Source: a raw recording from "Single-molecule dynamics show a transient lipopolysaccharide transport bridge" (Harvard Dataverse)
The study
The authors film single dye-labelled subunits (LptA, B, C, D or E) of the machine that carries lipopolysaccharide from the inner to the outer membrane, in bacteria inferred to be live Escherichia coli, and compare conditions that alter it.

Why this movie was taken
It is one of several uninduced controls in an arabinose series (dose labels 0, 1, 5, 15, 30; concentrations unknown). The cells carry arabinose-inducible LptC(G153R), a mutant with disrupted binding to LptA; here no arabinose was given, and no stimulus is recorded. Yellow to white is labelled LptC, the subunit anchored in the inner membrane (tag and dye unknown), seen by TIRF, which lights only the cell side next to the coverslip. Blue is cell bodies from one inverted phase-contrast still taken about 24 s earlier and repeated in every frame: it cannot show change and may be slightly offset. 150 frames, 0.10 s apart (0 to 15.2 s), from the start of a 51 s recording; 30.7 µm square crop, chosen for many spots, 0.080 µm per pixel. Smoothed, static background subtracted, fixed contrast, no bleach or drift correction. Spots can vanish by bleaching, blinking or leaving the lit zone; some may be dye on the glass. Brightness and spot counts cannot be compared between movies.

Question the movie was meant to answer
How do labelled LptC molecules behave over time in uninduced cells, as a reference for cells induced to make LptC(G153R)?

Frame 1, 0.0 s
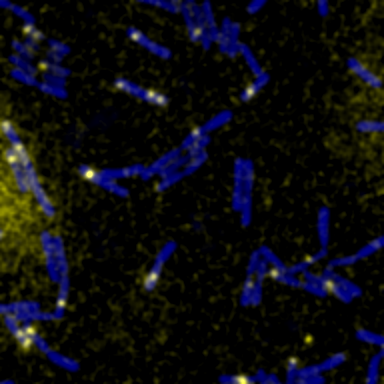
These rod-shaped bacteria, inferred to be *E. coli*, must carry newly made lipopolysaccharide (LPS) across the watery periplasm to build their outer membrane. In the established model, the ATPase LptB, working with LptF and LptG, extracts LPS from the inner membrane and pushes it through LptC and LptA to LptD and LptE, which insert it into the outer surface. LptC, anchored in the inner membrane by a single helix, docks LptA through its periplasmic domain. That contact completes the bridge and should tie LptC to the slow-moving outer membrane machinery, whereas unbridged LptC should diffuse more freely. Tracking LptC can therefore probe bridge assembly. The LptC(G153R) mutant, which binds LptA poorly, has not been induced here, so this is the reference state.

At the start, labelled LptC appears as sparse, compact spots: many cells show none and others one to a few, some near cell ends. The sharp spots probably report molecules moving little while imaged; faster ones may blur into the weak signal along some rods. Each spot could hold one or several molecules, and the isolated spot away from any cell is probably dye on glass. One frame cannot separate bridged from free LptC; persistence and movement must do that.

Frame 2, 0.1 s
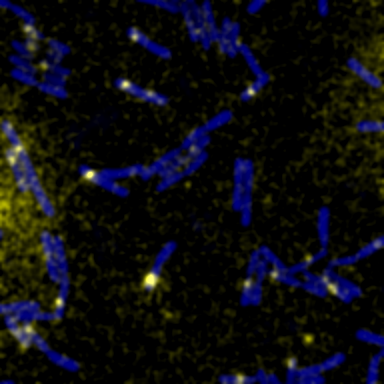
LptC already shows both steady and changeable signals within one exposure step. Several spots stay put, including those near the end of one rod in the central chain and near the bend of the left-hand chain. This is what LptC held in a bridge to the outer membrane should do. Elsewhere the signal shifts: three close spots in the lower-left cells blur into a weaker patch, and a spot in the top cluster is lost. For comparison, inner-membrane proteins diffusing at about 0.1 µm²/s would move roughly 0.2 µm in 0.1 s, so free LptC could blur or shift this quickly, though blinking or bleaching could also dim it.

In one lone rod, two weak signals near the cell end give way to one bright spot. This is far too fast for new synthesis; molecules may have overlapped, slowed, or recovered from a dark state. A single step cannot show binding, because the suspected glass-bound dye also stays still.

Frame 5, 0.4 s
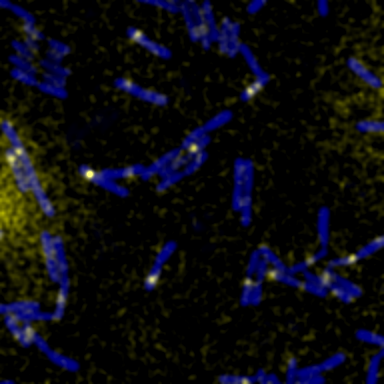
LptC now separates into molecules that hold their place and others that keep shifting. The spot near the end of the central chain stays sharp through every exposure, so it has been confined for at least 0.3 s, as a bridge-bound LptC should be, though one spot cannot prove LptA binding. By contrast, the spot near the left-hand chain's bend, which I earlier called steady, dims and smears along its rod, so it is a weaker candidate for anchored LptC.

In the lone short rod, the bright spot collapses within one exposure to a faint streak, then partly recovers beside the same cell end. LptC there is probably moving within the curved pole, or two molecules are separating and overlapping again, although blinking fits too. A spot also sharpens in the right-hand chain where the signal had been spread along the rod, perhaps LptC slowing.

The suspected glass-bound dye disappears in one step between 0.2 and 0.3 s, showing that abrupt loss need not mean LptC unbinding.

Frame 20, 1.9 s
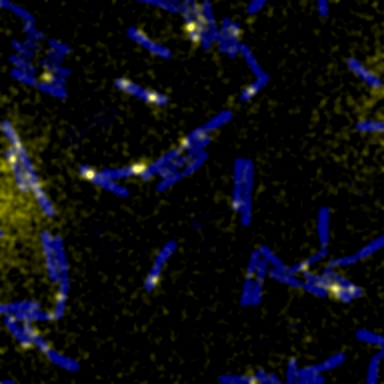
LptC now shows a range of residence times, some molecules staying put for over a second and others only briefly. The molecule near the end of the central chain remains sharp throughout, extending its confinement to 1.9 s and strengthening the case for bridging, though adhesion or dye on the glass could do the same. In the last rod of the chain hanging from the top cluster, another LptC has also kept one position since the start.

Near the left-hand chain's bend, LptC drops out at 0.8 to 0.9 s but is back within about 0.3 µm by 1.1 s and stays. That fits blinking or quick recapture, and makes it a candidate for anchored LptC again.

In the long left-hand rod, LptC gathers near the lower pole by 0.6 s, stays until about 1.4 s, then gives way to weaker signal spread along the rod. This is what a molecule leaving a temporary complex and diffusing away would do, although bleaching while another LptC enters the lit zone fits equally well.

The lone short rod loses its polar spot at 1.0 s and regains it at 1.3 s, so its earlier collapse was not bleaching; LptC there probably moves around the pole, or its dye blinks. New spots elsewhere, including the top cluster, probably report LptC slowing or becoming visible, not synthesis.

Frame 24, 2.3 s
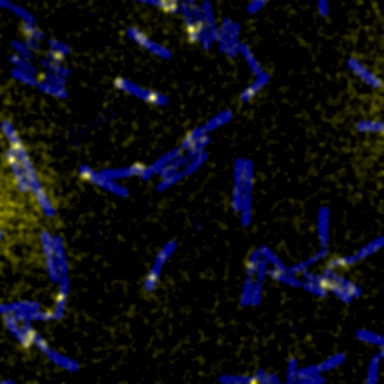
LptC in a single rod shows both behaviours side by side. In the lone rod above the central chain, one LptC spot stays fixed and sharp from 1.9 to 2.3 s, while signal at the opposite pole sharpens at 2.0 s, nearly disappears by 2.2 s and returns at 2.3 s. The fixed spot is what LptC held in a bridge should look like; the polar one is probably LptC moving around the curved pole, or its dye blinking.

The long-lived spot near the end of the central chain stays bright until 2.1 s, then dims, elongates and shifts roughly 0.3 µm toward the pole by 2.3 s. Its confinement may be ending, as expected if LptC leaves a bridge, but one of several overlapping molecules bleaching could shift the centre too. Further along that chain, a bright spot drops abruptly to a weak remnant between 1.9 and 2.0 s, perhaps because one molecule bleached or left another behind. With no stimulus recorded, any release here would be normal turnover.

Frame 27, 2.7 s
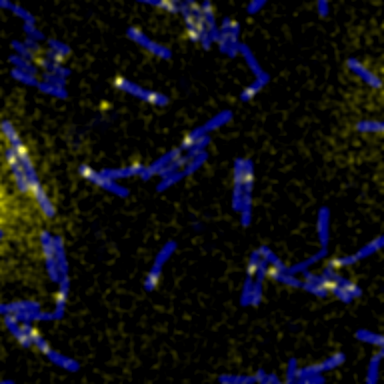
LptC near the end of the central chain remains confined, so I was premature to suggest at 2.3 s that it might be leaving a bridge: its spot sharpens again at 2.4 and 2.6 s within about 0.3 µm of its 2.3 s position. A bridged LptC wobbling with its complex could do this, as could a second LptC overlapping it. In the lone rod above, the fixed LptC also holds its place, now for about 1 s since it appeared at 1.6 s, though dimmer at 2.7 s; the signal at its opposite pole fades, then brightens sharply, again suggesting motion around the pole or blinking.

In the long left-hand rods, LptC signal smears at 2.4 to 2.6 s and refocuses by 2.7 s, as expected if mobile molecules diffuse and briefly slow, although different molecules could be appearing in turn.

A spot away from any cell appears by 2.4 s and then barely moves. It is probably dye settling on glass, again showing that stillness alone cannot prove bridging.

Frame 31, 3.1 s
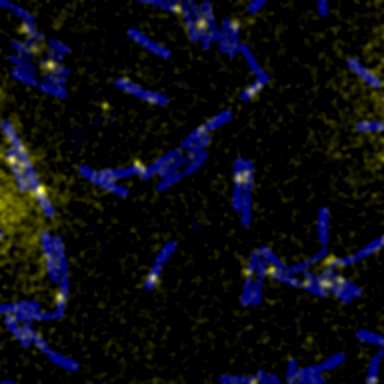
The longest-held LptC in the central chain, near its end, drops out of view: its spot is sharp at 2.8 s, dims at 2.9 s and is gone by 3.0 s. Its observed stay of almost 3 s is therefore a minimum bound time. Bleaching is probably the simplest cause, because no equally bright spot appears nearby, but release into fast diffusion could leave only the faint signal now further along the rod. In the lone rod above, both signals also fade to traces by 2.9 to 3.0 s, so the fixed LptC there ends just as ambiguously.

Other LptC molecules stay confined. Near the left-hand chain's bend and in the chain hanging from the top cluster, LptC has not left its position. The lone short rod holds a sharp spot from 2.8 to 3.1 s, within about 0.3 µm of where LptC returned at 1.3 s, so its flicker since then is better explained by a blinking dye or small wobble than by travel around the cell. In the long left-hand rod, smeared signal weakens and then condenses into one bright spot at 3.1 s, probably LptC slowing or a second molecule becoming visible.

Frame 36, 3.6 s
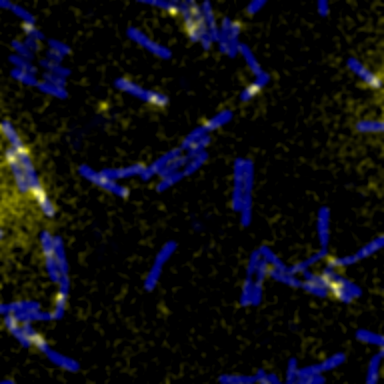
LptC leaves its fixed positions in two visibly different ways. In the lone short rod, the polar spot stays sharp until 3.3 s, then vanishes in one step, leaving the rod dark through 3.6 s. It had kept within about 0.3 µm since 1.3 s despite flicker, so this stay lasted about 2 s. So clean a loss suggests bleaching or a longer dark state of one or a few dyes, although a molecule moving quickly to the unlit side of the cell could also vanish.

In the long left-hand rod, the newly condensed LptC instead brightens to a compact peak at 3.2 to 3.3 s, then stretches along the rod by roughly half a micrometre toward the lower pole by 3.6 s. Probably two or more LptC molecules briefly overlapped and at least one then moved off, as release from a bridge would allow, but another molecule entering beside a fixed one fits too.

Meanwhile, LptC in a rod of the top cluster stays put from 3.2 to 3.6 s, so confinement continues elsewhere without any stimulus.

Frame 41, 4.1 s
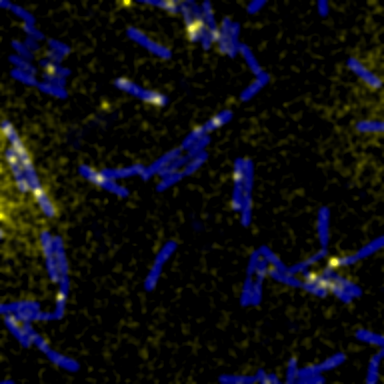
One of the stillest LptC molecules now disappears cleanly. In the last rod of the chain hanging from the top cluster, LptC has sat at one position since 0 s, as motionless as dye on glass apart from brief stretching near 3.6 s. It is lost in a single step between 4.0 and 4.1 s, leaving the rod dark. A stay of 4 s is what bridging to the slow outer membrane would give, and loss this abrupt, with no signal spreading along the cell, fits one dye bleaching better than release.

LptC in the long left-hand rod keeps exchanging between compact and spread states, so the stretching I linked to release at 3.6 s was not a one-way departure. The signal gathers into a bright peak at 3.7 s, collapses in the next exposure, splits into two at 3.9 s and ends as one sharp spot further from the lower pole. Probably a few mobile LptC molecules cross and briefly pause within about a micrometre, though blinking could mimic this.

LptC in the left-hand chain, and where two rods meet at the left of the central chain, holds position throughout. In the lower-left cells a spot sharp at 3.7 to 3.8 s fades by 4.1 s. In the lone rod above the central chain, LptC is again visible near both ends, so that cell's label was not exhausted at 3.0 s.

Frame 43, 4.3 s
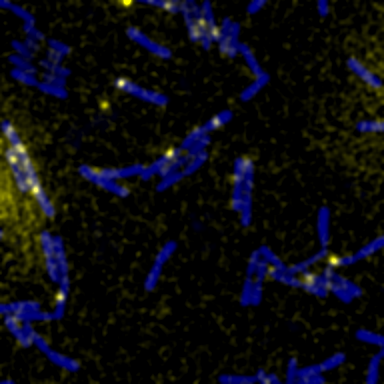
LptC continues to exchange between confined and mobile states without induction. Where two rods meet at the left of the central chain, the LptC that had held position loses its sharp spot by 4.2 s. Only weaker signal remains, along one rod and briefly at the other's tip. Release into diffusion would look like this, although bleaching that unmasks other mobile LptC fits too. Further along the chain, a spot emerges at 4.2 s and sharpens in place by 4.3 s, probably a different LptC slowing or entering the lit zone.

In the lone rod above, signal at one pole disappears as the opposite pole sharpens. Crossing the roughly 2.5 µm between them in 0.1 s is too far for membrane diffusion, so these are probably separate molecules changing independently.

LptC in the left-hand chain stays fixed. In the long left-hand rod, a spot dims then resharpens within about 0.3 µm, supporting brief local confinement, or blinking, rather than departure.

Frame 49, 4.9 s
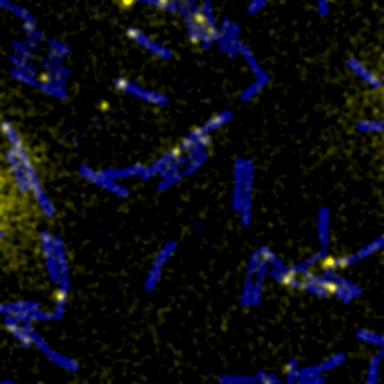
LptC again settles briefly and then leaves its site. In the long left-hand rods, one site has carried LptC signal since 2.7 s; it brightens from 4.3 s, peaks near 4.6 s and holds position through 4.7 s, then collapses by 4.8 s. Probably another molecule joined one already held there, and the loss fits release into diffusion, but also bleaching. In the shorter rod alongside, an LptC spot fixed since 0 s drops out at the end of this interval, after a stay of about 4.8 s, among the longest so far and a good match to bridging.

The off-cell spot, probably glass-bound dye, dims from 4.4 s, vanishes at 4.7 s and returns in place by 4.9 s. The dye therefore probably blinks without moving, which strengthens blinking as the explanation for the flickering polar LptC noted earlier. It also weakens any claim of release at the central chain, where a spot disappears at 4.6 s and one reappears about 0.5 µm away by 4.9 s.

In the lone rod above, both poles are bright together at 4.7 to 4.8 s, confirming at least two LptC populations. LptC in the left-hand chain stays fixed despite dimming.

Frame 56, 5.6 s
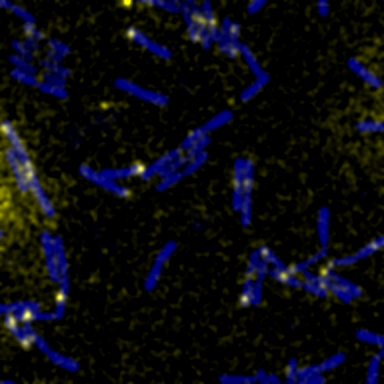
LptC leaves one site and reappears at others, still without induction. In the lone rod above the central chain, LptC stays focused at one pole until 5.3 s. At 5.4 s it gives way to weaker signal spread along the rod, and the cell is nearly dark by 5.6 s. Release into diffusion followed by bleaching would look like this, but bleaching that unmasks LptC already moving there fits too. This cell also recovered after fading at 3.0 s, so the loss may be temporary. In the lone rod just below the top cluster, LptC lost from one pole in the first few seconds is back there, holding from 4.7 to 5.6 s.

In the middle of the central chain, where the horizontal rod meets its neighbours, weak LptC signal builds to a sharp spot at 5.6 s, close to where LptC was visible until about 3.7 s and over 3 µm from the site lost at 4.2 s. LptC may be rebinding there, or a dye may be recovering; as this is a cell end, curved membrane could also favour repeated sightings without a bridge.

LptC in the left-hand chain remains fixed, now for over 4 s without a break despite flicker, and at nearly the same place since the start. That makes it the strongest current candidate for bridged LptC.

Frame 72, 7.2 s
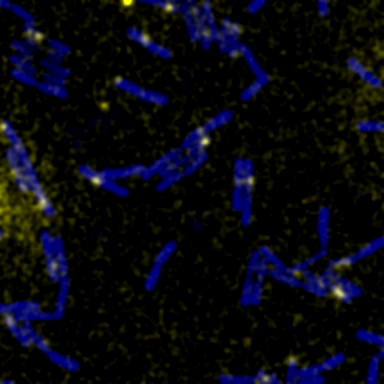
LptC in the left-hand chain, the strongest candidate for bridged LptC, now leaves view: its spot persists at 6.8 s and is gone by 6.9 s. It had stayed within about 0.1 µm since 1.1 s, so the observed stay is nearly 6 s, and flickering signal lay close by from the start. A spot sharpens in the rod above in the same exposure, but crossing over 2 µm so quickly is implausible for membrane diffusion, so it is probably another LptC. Bleaching or unbinding could explain the loss.

Another lone rod, just below the top cluster, offers a better case for release. LptC holds near its pole from 4.7 to 6.6 s, gives only weak signal at 6.7 s, then focuses about 0.9 µm along the cell by 7.2 s, as if it diffused and slowed again. A single-helix test protein in this membrane diffuses at about 0.4 µm²/s (PMC4276291), which would cover that distance in time, so one molecule suffices, though two would fit too.

Confinement also starts afresh: in the upper central chain, LptC holds one position from 6.0 to 7.2 s. The lone rod that was nearly dark at 5.6 s shows polar LptC again by 6.9 s, so that loss was temporary.

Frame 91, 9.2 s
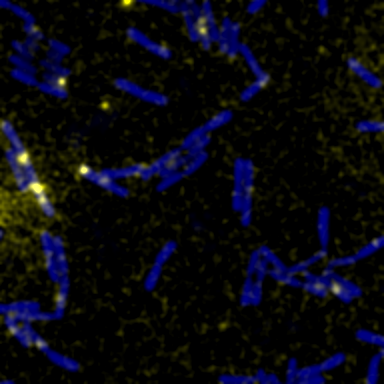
Mobile LptC can now be followed from one exposure to the next. Where two rods meet in the central chain, LptC lingers until 7.7 s, then travels about 1 µm to the pole by 8.1 s and fades; a spot, the same molecule or another, holds at that tip from 8.8 to 9.2 s. In the lone rod above, LptC moves about 0.9 µm from near one end toward mid-cell between 7.4 and 8.0 s, then is lost, while the opposite pole goes dark by 7.8 s. Only weak signal is seen there later. In the lone rod below the top cluster, LptC continues away from its former pole. These moves correspond to roughly 0.1 to 0.2 µm²/s, slower than the 0.4 µm²/s of a single-helix test protein in *E. coli* (PMC4276291), so LptC may be travelling with LptB, LptF and LptG rather than alone, although only slow molecules stay sharp enough to follow.

Restrained LptC persists beside them. In the long left-hand rod, a bright spot present by 7.7 s is still there at 9.2 s, having wandered by up to about 0.6 µm; its changing shape suggests several molecules overlapping. A second signal emerges by 8.6 s and shifts about 0.8 µm along the rod. In the upper-left cluster, LptC appears at 9.0 s and stays.

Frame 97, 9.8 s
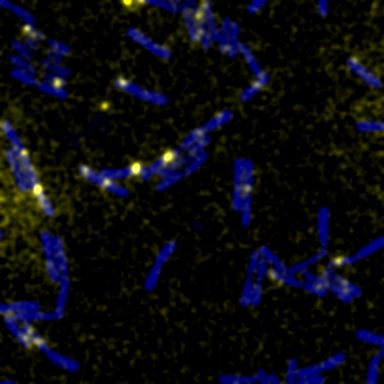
LptC gathers into new confined sites in the central chain. Signal flares near the junction of two rods at 9.3 s, weakens, then refocuses there by 9.6 s and brightens through 9.8 s. In the adjoining rod, LptC condenses by 9.5 s and stays within a few tenths of a micrometre. The sites are over 2 µm apart, so they are probably separate molecules, each slowing as bridging to LptA would allow. Still, 0.2 to 0.3 s is a short hold, and curved membrane or overlapping dyes could contribute. Longer holds continue: LptC at the chain's tip stays put from 8.8 s, and LptC in the upper-left cluster from 9.0 s.

In the long left-hand rod, the restrained LptC stays sharp until about 9.5 s, fades by 9.7 s and is back within about 0.1 µm at 9.8 s, favouring a blink or rapid recapture over lasting release. The second signal stays visible about 3 µm away, so the two are independent.

In the lone rod above the chain, polar LptC returns by 9.5 s, so the earlier loss did not bleach all its labelled molecules.

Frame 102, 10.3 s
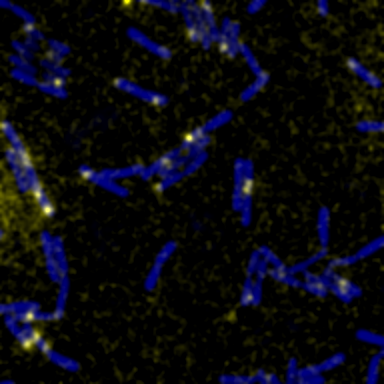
LptC's new sites in the central chain weaken after less than a second. At the junction of two rods, LptC holds roughly in place but dims from 10.0 s and is gone by 10.3 s. In the adjoining rod it stays bright until 10.2 s, then leaves only weak signal. Another spot appears over 2 µm away at 10.2 s, too far for membrane diffusion in one exposure, so it is probably a different LptC. Release into fast diffusion would spread the signal this way, but stepwise bleaching or blinking of several dyes fits the junction's gradual dimming better. At the chain's tip, LptC that had held since 8.8 s begins to shift away from the pole by 10.3 s.

In the long left-hand rod, the bright LptC spot weakens between 9.9 and 10.0 s as another sharpens near the lower pole, about 1.6 µm away, and stays to 10.3 s. These are probably separate molecules too, the second perhaps slowing or held by the curved pole.

The off-cell dye also fades by 10.1 s, after more than 7 s in one place, so a dye can outlast every LptC stay so far, yet loss alone still cannot establish unbinding. Meanwhile, LptC in the upper-left cluster stays fixed throughout, so confinement continues.

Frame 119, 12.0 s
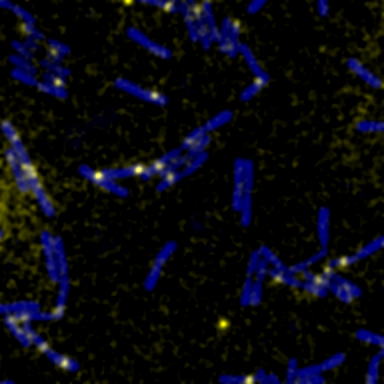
LptC still mixes restrained and mobile behaviour without induction. In the upper-left cluster, LptC keeps one position through 12.0 s, about 3 s since it appeared at 9.0 s and the best current match to a bridge. In the central chain, the LptC that had sat at the tip from 8.8 s drifts about 0.8 µm to the junction of two rods by 10.7 s. It drops out at 10.9 s, returns by 11.1 s and holds there to 12.0 s. Release, diffusion and renewed restraint of one molecule would look like this, as would two molecules. In the middle of the chain, the LptC that dimmed at 10.3 s brightens again by 10.5 s and stays visible to 12.0 s while wandering about half a micrometre, so that dimming was no lasting departure. In the adjoining rod, signal shifts about 1 µm between 10.9 and 11.2 s, then fades before returning, as mobile LptC or separate molecules would.

In the long left-hand rod, polar LptC stays to 11.0 s, about 1 s in all, and is lost by 11.2 s through release or bleaching. Meanwhile, a bright, immobile off-cell spot appears by 11.7 s, probably glass-bound dye.

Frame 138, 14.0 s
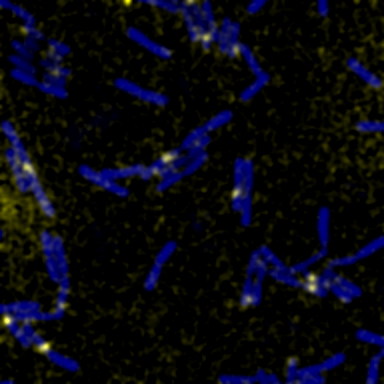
LptC loses several restrained molecules while others settle, so turnover continues without induction. In the upper-left cluster, the long-held LptC stays put until 12.9 s and is lost in one step by 13.0 s, after nearly 4 s in all. LptC in the lower lone rod above the central chain disappears just before, by 12.8 s. Either could have left a bridge, but the recent off-cell dye also vanishes, by 12.6 s, so bleaching or blinking remains as likely.

Where two rods meet in the central chain, LptC flickers and fades between 12.3 and 12.6 s and refocuses at 13.2 to 13.9 s about 0.5 µm nearer the pole, then is lost by 14.0 s. Recapture at another site, or a second molecule, fits the shift better than one dye blinking in place.

In the long left-hand rod, LptC condenses near the lower pole by 13.1 s, stays until 13.7 s, then gives way to diffuse signal. Two LptC spots in the lower-left cells hold to 14.0 s, one from 12.8 s and one from about 13.1 s. The first is probably fresh confinement; the second lies where LptC had already flickered since 11.8 s.

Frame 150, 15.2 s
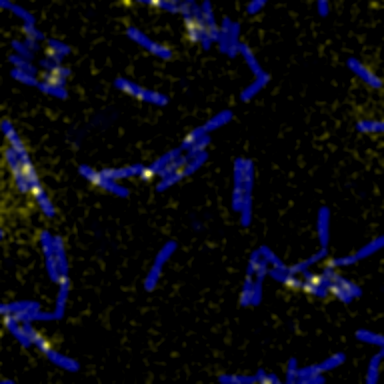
LptC ends this reference period still exchanging between restrained and mobile states. Its best-held examples are two spots in the lower-left cells: one keeps its place from 12.8 to 15.2 s, and the other flickers but stays within a few tenths of a micrometre, as bridging predicts. In the upper-left cluster, LptC is seen again from 14.8 s close to the site lost at 13.0 s, which recapture by a lasting complex or dye recovery could explain. In the central chain, one LptC holds until 14.4 s and then fades. Another, about 1.2 µm away, is already visible and remains near a cell end to 15.2 s despite dimming, so this is probably turnover among molecules rather than one moving.

In the lower lone rod, LptC reappears by 14.2 s and holds for about 0.7 s. Its signal stretches along the cell at 14.8 s and leaves weak traces up to 1.5 µm away, which release or a second molecule could give.

An off-cell spot at 14.2 s vanishes and returns in place at 14.8 s, exactly where bright dye sat from 11.7 to 12.4 s. It is probably one blinking dye with dark states of over a second. Observed stays therefore remain rough estimates of binding, and cells induced to make LptC(G153R) would need comparing by tracked mobility across many molecules.

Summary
In the established model, LptB, LptF and LptG extract LPS from the inner membrane, and LptC passes it through LptA to LptD and LptE in the outer membrane. Bridged LptC should be restrained, while unbridged LptC should diffuse. With no induction, labelled LptC showed both kinds of behaviour throughout. The longest stays were near the left-hand chain's bend (nearly 6 s, until 6.8 s), in the short rod beside the long left-hand rod (0 to 4.8 s), in the chain hanging from the top cluster (0 to 4.0 s), in the upper-left cluster (9.0 to 12.9 s) and near the end of the central chain (0 to 2.9 s). Other stays lasted under a second. Between stays, some LptC moved visibly: about 1 µm to a pole at 7.7 to 8.1 s in the central chain, and 0.9 µm along a lone rod at 7.4 to 8.0 s. Spots kept being lost and replaced up to 15.2 s. The share of nearly still molecules was highest in the first 6 s, but a few long-held spots account for that, and another uninduced movie showed no such fall.

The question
The movie answers this partly. Uninduced LptC mixes positions held for about 0.3 to 6 s with molecules that shift within a few exposures. Followed spots moved a median of 0.21 µm in 0.4 s (0.22 µm in another uninduced movie), against 0.05 µm for off-cell dye, so most trackable LptC is not simply stuck to glass; the fastest molecules blur and are missed. This suits a reference containing bridged and free LptC, but LptA is not seen, so bridging is inferred, and LptC held in LptB, LptF and LptG without LptA could also be slow. Off-cell dye lasted from a few tenths of a second to over 7 s, and blinked in place at 4.7 to 4.9 s and 14.2 to 14.8 s, so stay length also reflects the dye. Bound fractions need many tracks. One movie at arabinose dose 30 gave a similar median (0.23 µm), so any G153R effect needs many induced cells.

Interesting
1. LptC reappears at preferred sites. In the long left-hand rod, a spot lay within about 0.4 µm of one site in nearly half of all exposures, including 2.7, 4.3, 9.8 and 15.2 s, more than at any other place along that rod. This could mark a lasting LptD/LptE site that recaptures LptC. Confidence is low to moderate, since blinking or close contact with the glass could do it. Two-colour imaging with LptD, and a uniform membrane dye to map contact, would test this.

2. Mobile LptC seems slow. The moves at 7.0 to 8.1 s give about 0.1 to 0.2 µm²/s, against 0.4 µm²/s for a single-helix test protein in *E. coli* (PMC4276291). LptC may diffuse together with LptB, LptF and LptG. Confidence is low, with few tracks and a bias toward slow ones. Shorter exposures, and tracking LptB beside LptC, would test it.

3. Cells differ in visible LptC. The lone short rod lost its spot by 3.4 s and showed no clear spot in any later exposure, while the lone rod above the central chain repeatedly recovered. Label supply may differ between cells, or bleaching may have exhausted one. Confidence is moderate for the difference and low for the cause. Counting bleaching steps per cell and measuring total LptC would separate these.

